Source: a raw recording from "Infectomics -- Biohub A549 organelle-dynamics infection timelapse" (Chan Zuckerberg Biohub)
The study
The archive films live A549 human lung adenocarcinoma cells carrying fluorescent organelle reporters, with or without flavivirus infection, on Mantis, a combined label-free and light-sheet microscope. With this marker, six fields of uninfected cells (well A1) and six of Zika virus infection at MOI 5 (well A2) were recorded.

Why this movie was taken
It is one uninfected control field, with no virus or vehicle added, for comparison with the Zika well. Top panel: fluorescence, green = SEC61B (endoplasmic reticulum), magenta = mCherry viral infection sensor. From general knowledge, not the record, such sensors are anchored in the ER and move into the nucleus once viral protease cuts them. Bottom panel: label-free phase of the same field, one plane. 66 frames, 30 min apart, 3.5 to 36 h after the other wells were infected (taking the archive's time as the first frame); 0.186 µm per pixel. Fluorescence is a projection that may not span the cells' whole depth, shown with gamma 0.7 and fixed contrast; the brightest parts can saturate. Bleaching, drift and focus are uncorrected. Fields of one well may overlap. The field was not chosen for what it shows and may be uneventful.

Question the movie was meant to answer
Without virus, how do the cells, their ER and the sensor signal look and behave over this period?

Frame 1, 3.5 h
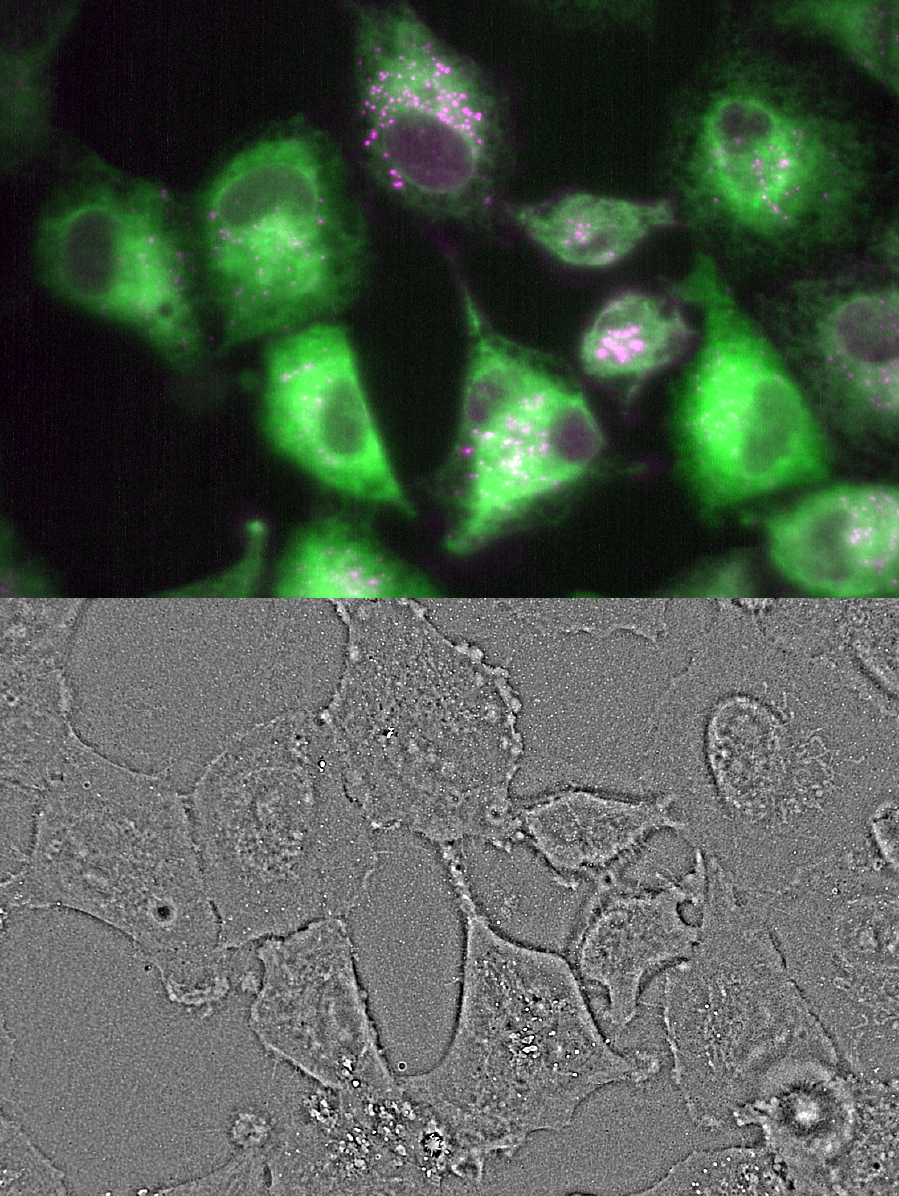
These A549 cells, an adherent lung adenocarcinoma line, are at rest as an uninfected baseline. SEC61B belongs to the channel that passes new proteins into the ER, so it traces that membrane: thick around the nucleus, continuous with the nuclear envelope, and thinning to a network at the spread edges. The mCherry sensor is normally held on ER by its anchor; viral protease would free it to enter the nucleus. This field tests how much sensor signal, ER change and cell turnover arise without that protease.

The cells are spread and subconfluent, with thin processes and bare substrate between them. SEC61B outlines dark nuclei and varies severalfold between cells, probably reflecting uneven reporter expression. The sensor is mostly not ER-like: it sits in juxtanuclear puncta, clumped in one small cell and scattered in the large upper one. These are probably lysosomes or autophagic bodies, because mCherry survives acid and proteolysis, but no marker confirms it. The triangular central cell seems to hold two nuclei. Its nuclei and that of the large upper cell carry a faint sensor haze, which without virus could be leakage, basal cleavage or out-of-focus light. So weak nuclear signal alone cannot indicate infection. The two small neighbouring cells might be recent daughters, though their division was not filmed.

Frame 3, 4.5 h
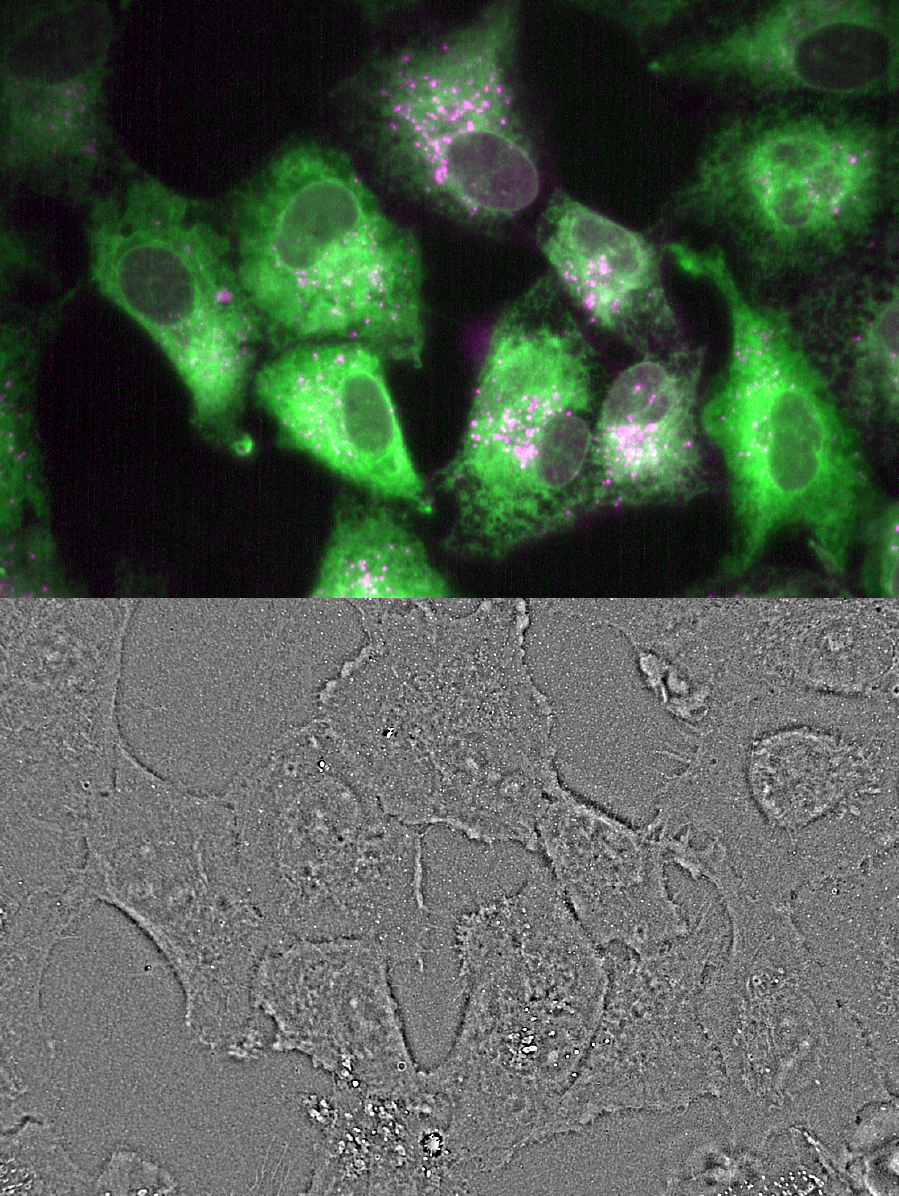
The two small cells are flattening onto the bare substrate, which fits daughters re-spreading after mitosis but does not prove it, since any poorly attached cell could do the same. Over an hour they broaden, their nuclei become distinct, and SEC61B fans into a fine peripheral network; probably protrusions open thin space into which ER tubules extend along microtubules. In the lower cell the tight sensor clump loosens into a juxtanuclear cluster. The triangular cell drops its long process for a broad, ER-filled margin and meets this neighbour. Sharper focus exaggerates the network and nuclear envelopes.

The second nucleus I suggested in the triangular cell is still suggested at 4.0 h but not visible now, so binucleation is unresolved. Other cells shift unevenly by several micrometres while debris on the substrate stays put, so they are migrating rather than being carried by drift.

Sensor puncta persist and the large upper cell's nuclear haze does not clearly rise, so this hour's remodelling gives no sign of progressive, infection-like nuclear entry.

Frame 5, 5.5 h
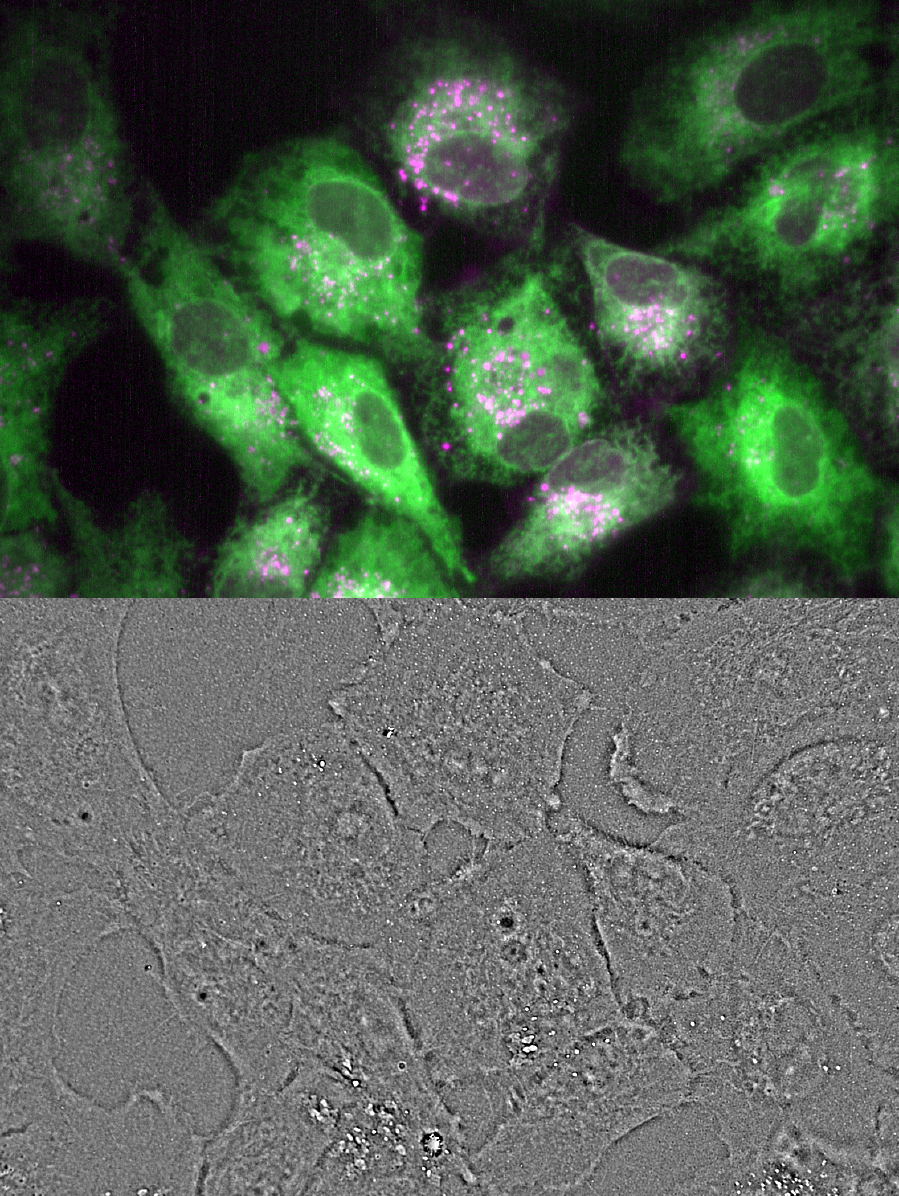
The cells are repolarising and crawling, redistributing ER as they go. The former triangular cell withdraws its lacy ER margin and becomes compact, while its neighbour, the lower small cell, elongates along the space it vacates, with its sensor cluster on the elongating side of the nucleus. The two small cells move apart, which weakly fits daughters separating. The bright cell beyond them loses its long process by 5.0 h and becomes broader, while a bright cell on the other side stretches into a spindle with a thin tail. Probably actomyosin contraction and adhesion turnover drive this, with ER following microtubules.

The compact cell now has an ER-free round inclusion matching a phase-dense body, perhaps a vacuole or lipid droplet. A fainter nucleus-sized void reappears, keeping binucleation possible.

Sensor puncta disperse in this cell and curve around the large upper cell's nucleus. Some overlie that nucleus, probably above or below it; nuclear haze does not clearly increase.

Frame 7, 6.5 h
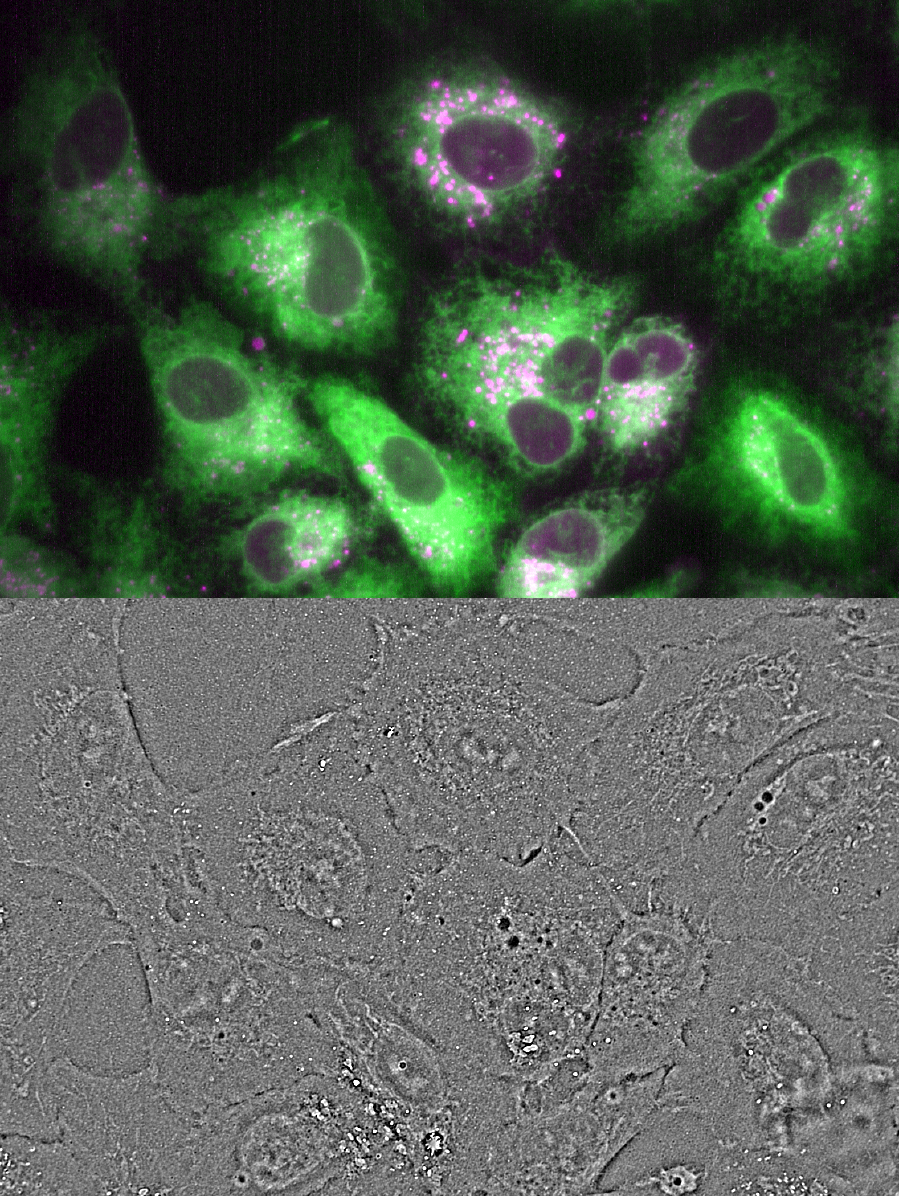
The central cell is now well supported as binucleate: two nuclei, each with its own SEC61B-lined envelope, lie side by side within one ER territory and one phase outline. The second sharpens by 6.0 h and is distinct by 6.5 h, with no division in between, so it probably predates the movie, perhaps from failed cytokinesis. The compaction I noted was brief, as this cell re-extends a lacy ER margin.

The upper small cell instead pulls in its pointed process and ER and presses against the binucleate cell. Its nucleus looks clefted, perhaps by an envelope fold, although fragmentation or nuclear overlap remains possible. The spindle cell retracts its tail mostly after 6.0 h, gathering cytoplasm there, probably through adhesion release and actomyosin contraction.

Nuclei look richer in sensor mainly because overlying SEC61B haze falls across many cells, fitting a focus shift more than sensor cleavage. Puncta leave the large upper cell's nuclear area, supporting an out-of-plane position.

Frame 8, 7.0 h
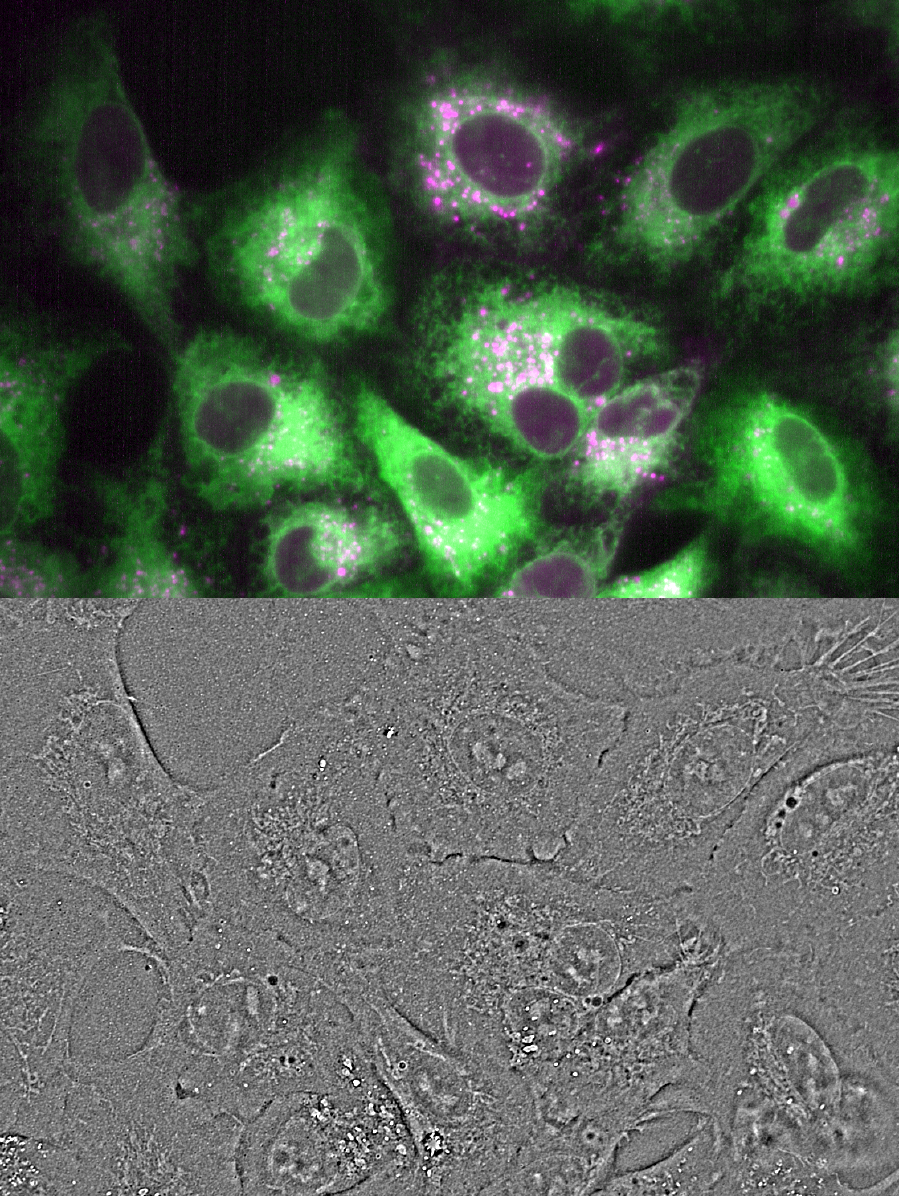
The small cell beside the binucleate cell reverses its retraction. Its ER extends again into a tapering process pointing away from that neighbour, and its nucleus lengthens along the same axis, probably because protrusion and cytoskeletal tension reshape nucleus and cytoplasm together. The apparent separate lobes become one elongated, still creased nucleus with a continuous SEC61B rim, which favours envelope folding over the fragmentation I had left open. A clefted nucleus in the cell at the far side also looks smoother.

The cell to the left of the large upper cell shows the opposite change: its oval nucleus becomes kidney-shaped, with the hollow facing its ER and sensor-puncta cluster. Crowded organelles around the centrosome probably indent it, though rotation could contribute.

The spindle cell broadens at the end where it had gathered cytoplasm and keeps a narrow tip opposite, consistent with a polarised crawl. The lower small cell moves away, leaving thin ER strands.

Both nuclei persist in the binucleate cell. Sensor puncta remain cytoplasmic and nuclear haze shows no clear rise, so these nuclear shape changes occur without virus.

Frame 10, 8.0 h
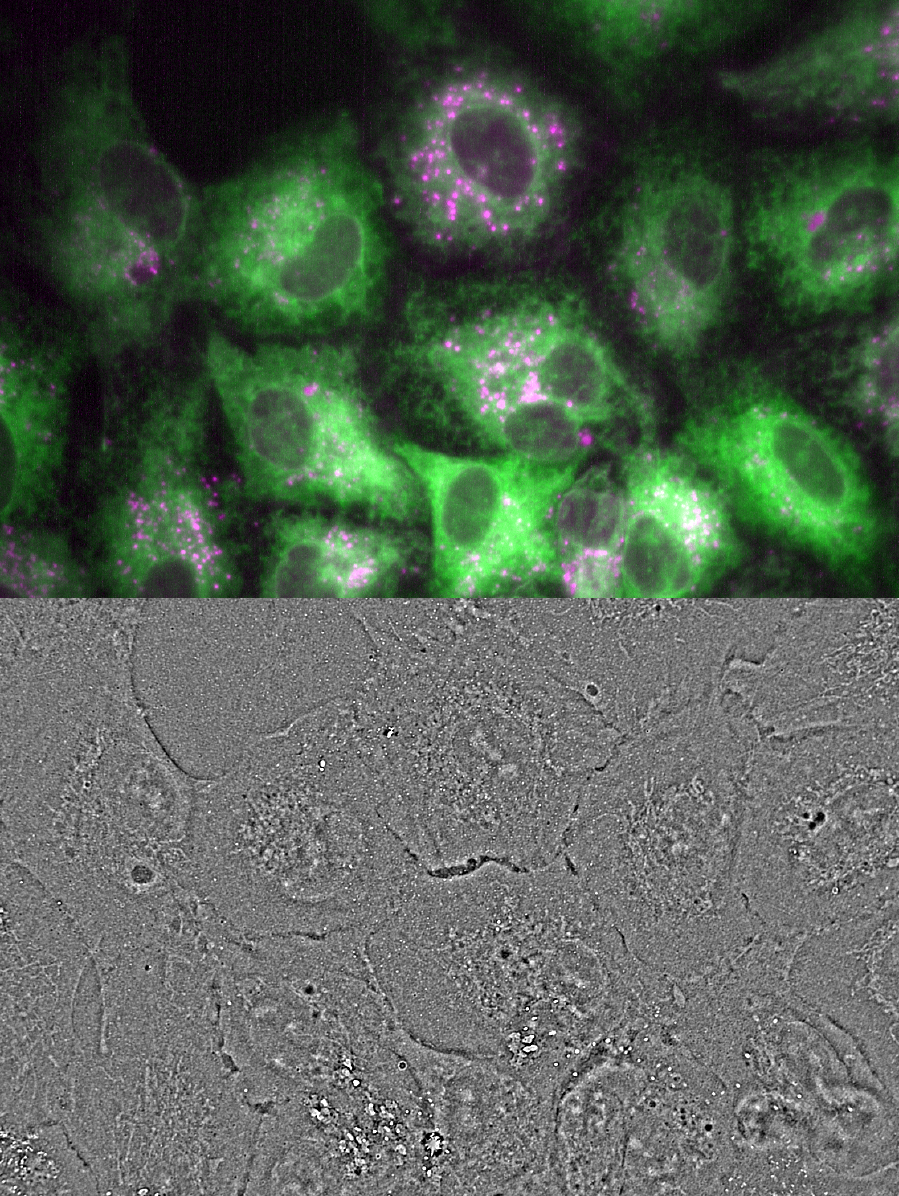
Neighbouring cells are closing the gaps between them and squeezing the small cell beside the binucleate cell. Its tapering process thins by 7.5 h and is gone by 8.0 h, so the extension I described did not last. The spindle cell broadens into several corners on one side while a bright cell advances over bare substrate on the other; probably adhesion loss and crowding both contribute. The gap between the left-hand cells also narrows.

In the upper-left cell, sensor signal now rings a round body about 4–5 µm wide that is dark in phase and was not evident at 7.5 h. It is probably a vacuole or engulfed material with a sensor-bearing, perhaps lysosomal, rim. This modestly supports an endolysosomal identity for the puncta.

The kidney-shaped nucleus has elongated and lost most of its hollow as its organelle cluster spreads, consistent with reversible indentation. SEC61B haze rises again over many nuclei, including the binucleate pair, with no sensor increase there, as expected for focus rather than cleavage.

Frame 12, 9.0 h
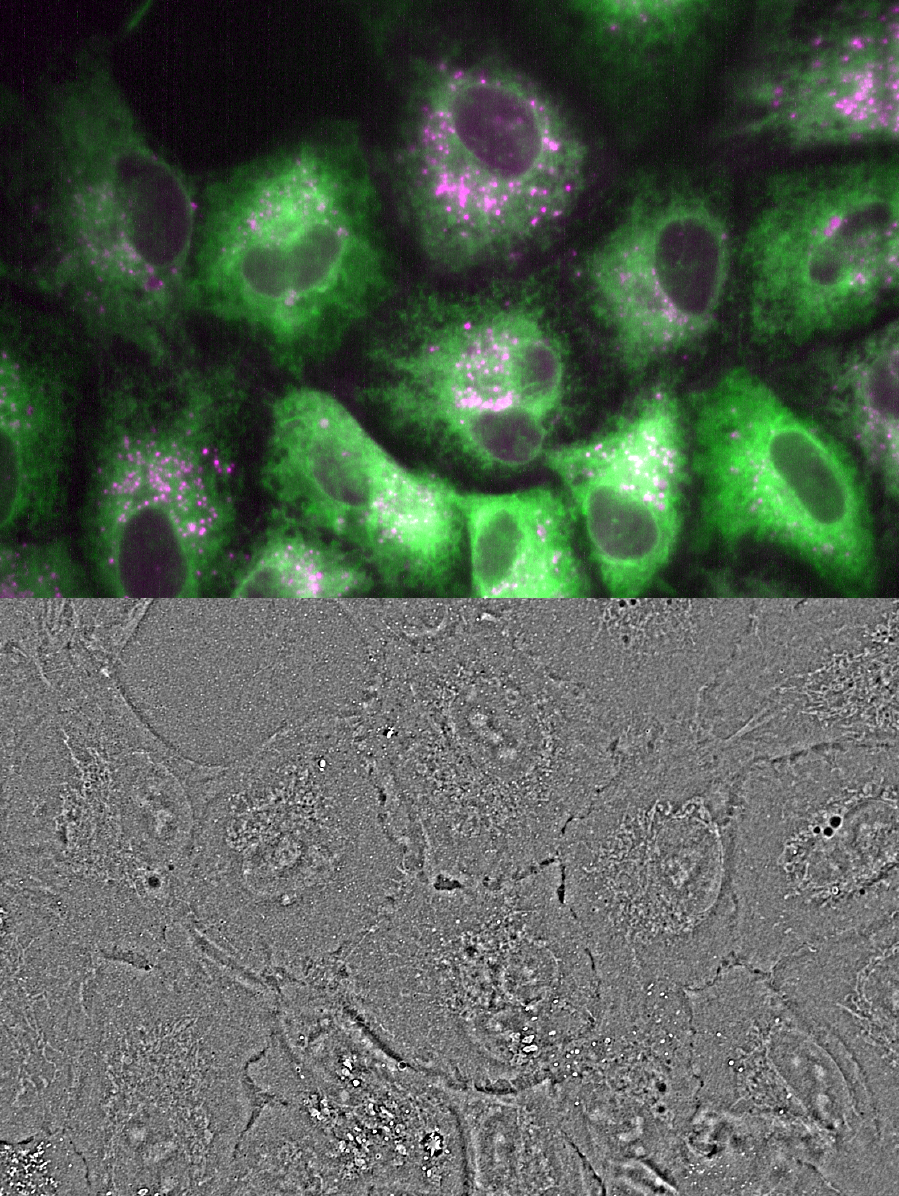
The squeezed small cell loses its place beside the binucleate cell. Only a rim remains at the field's edge by 8.5 h and none by 9.0 h, so migration out is likely but its fate is unknown. The bright neighbour moves into the space, then extends ER-filled points toward the binucleate cell. With the former spindle cell and the elongating cell to its left, it forms a smooth arc around that cell. Phase shows cell borders meeting there, so the SEC61B-poor gap is probably thin lamella rather than bare substrate.

In the large upper cell, the nucleus shifts several micrometres while sensor puncta gather behind it, consistent with repolarisation. The kidney-shaped nucleus becomes deeply notched beside its organelle cluster again, strengthening the case for reversible indentation. In the upper-left cell, the sensor-ringed body shrinks to a small phase-dark remnant with puncta, probably through fluid loss or fusion with lysosomes, though focus may contribute.

Nuclei again look darker as SEC61B haze falls, without clear sensor entry.

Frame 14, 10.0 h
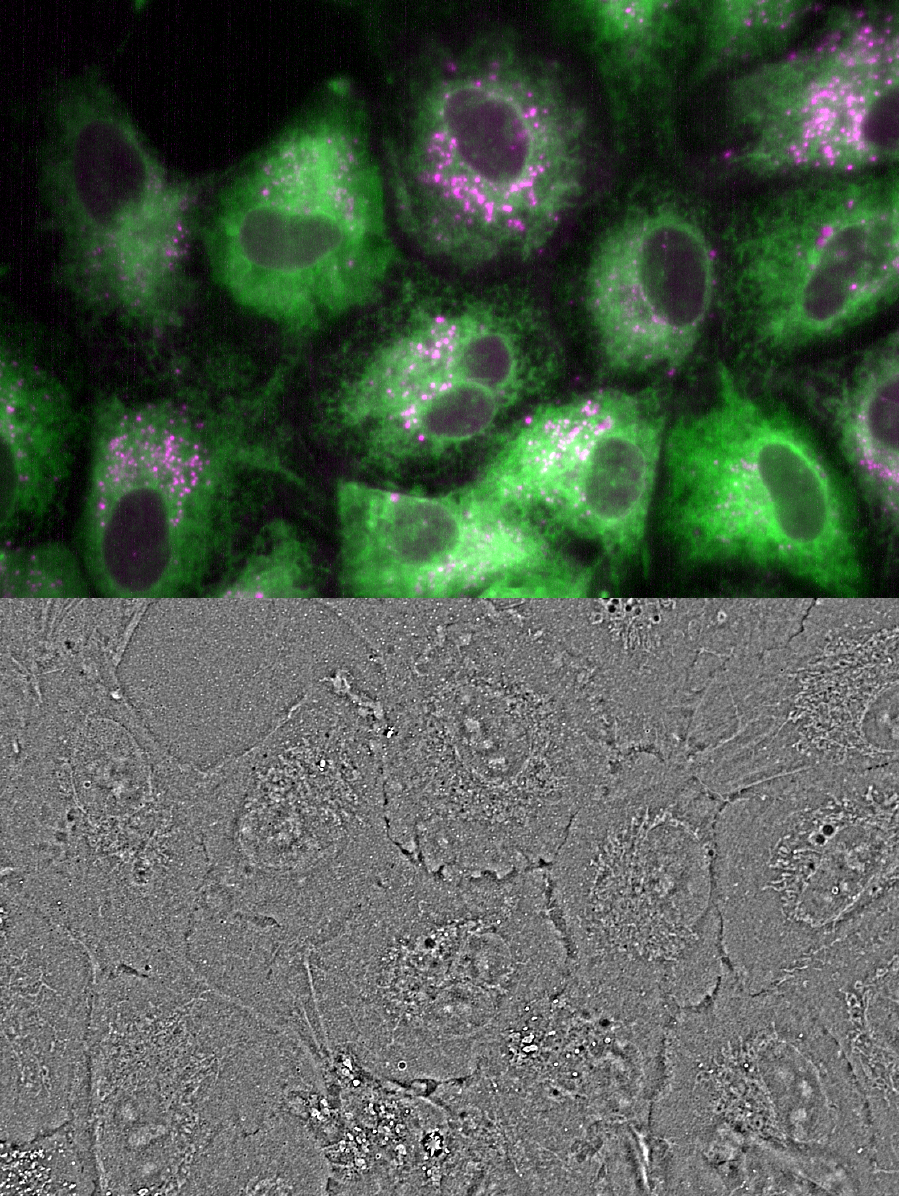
The bright cells around the binucleate cell are exchanging places, breaking the arc they formed. The elongating cell gives up its far end and shortens into a squarer shape as its nucleus and ER shift sideways; the former spindle cell is nearly out of the field by 10.0 h; and their bright neighbour extends ER across the gap between them. Its nucleus is widened at 9.5 h and upright at 10.0 h, probably turning or deforming as the cell repolarises. The binucleate cell meanwhile spreads lacy ER around most of its margin, and its nuclei draw together with sensor puncta along one side.

In the upper-left cell, the nucleus and organelle-rich cytoplasm reorient relative to each other in both fluorescence and phase, suggesting cytoskeletal repositioning. The notched nucleus smooths by 9.5 h, again reversibly, and that cell then extends an ER-filled point toward bare substrate.

In the large upper cell, sensor puncta tighten into a crescent under the nucleus, with no clear nuclear rise there or elsewhere.

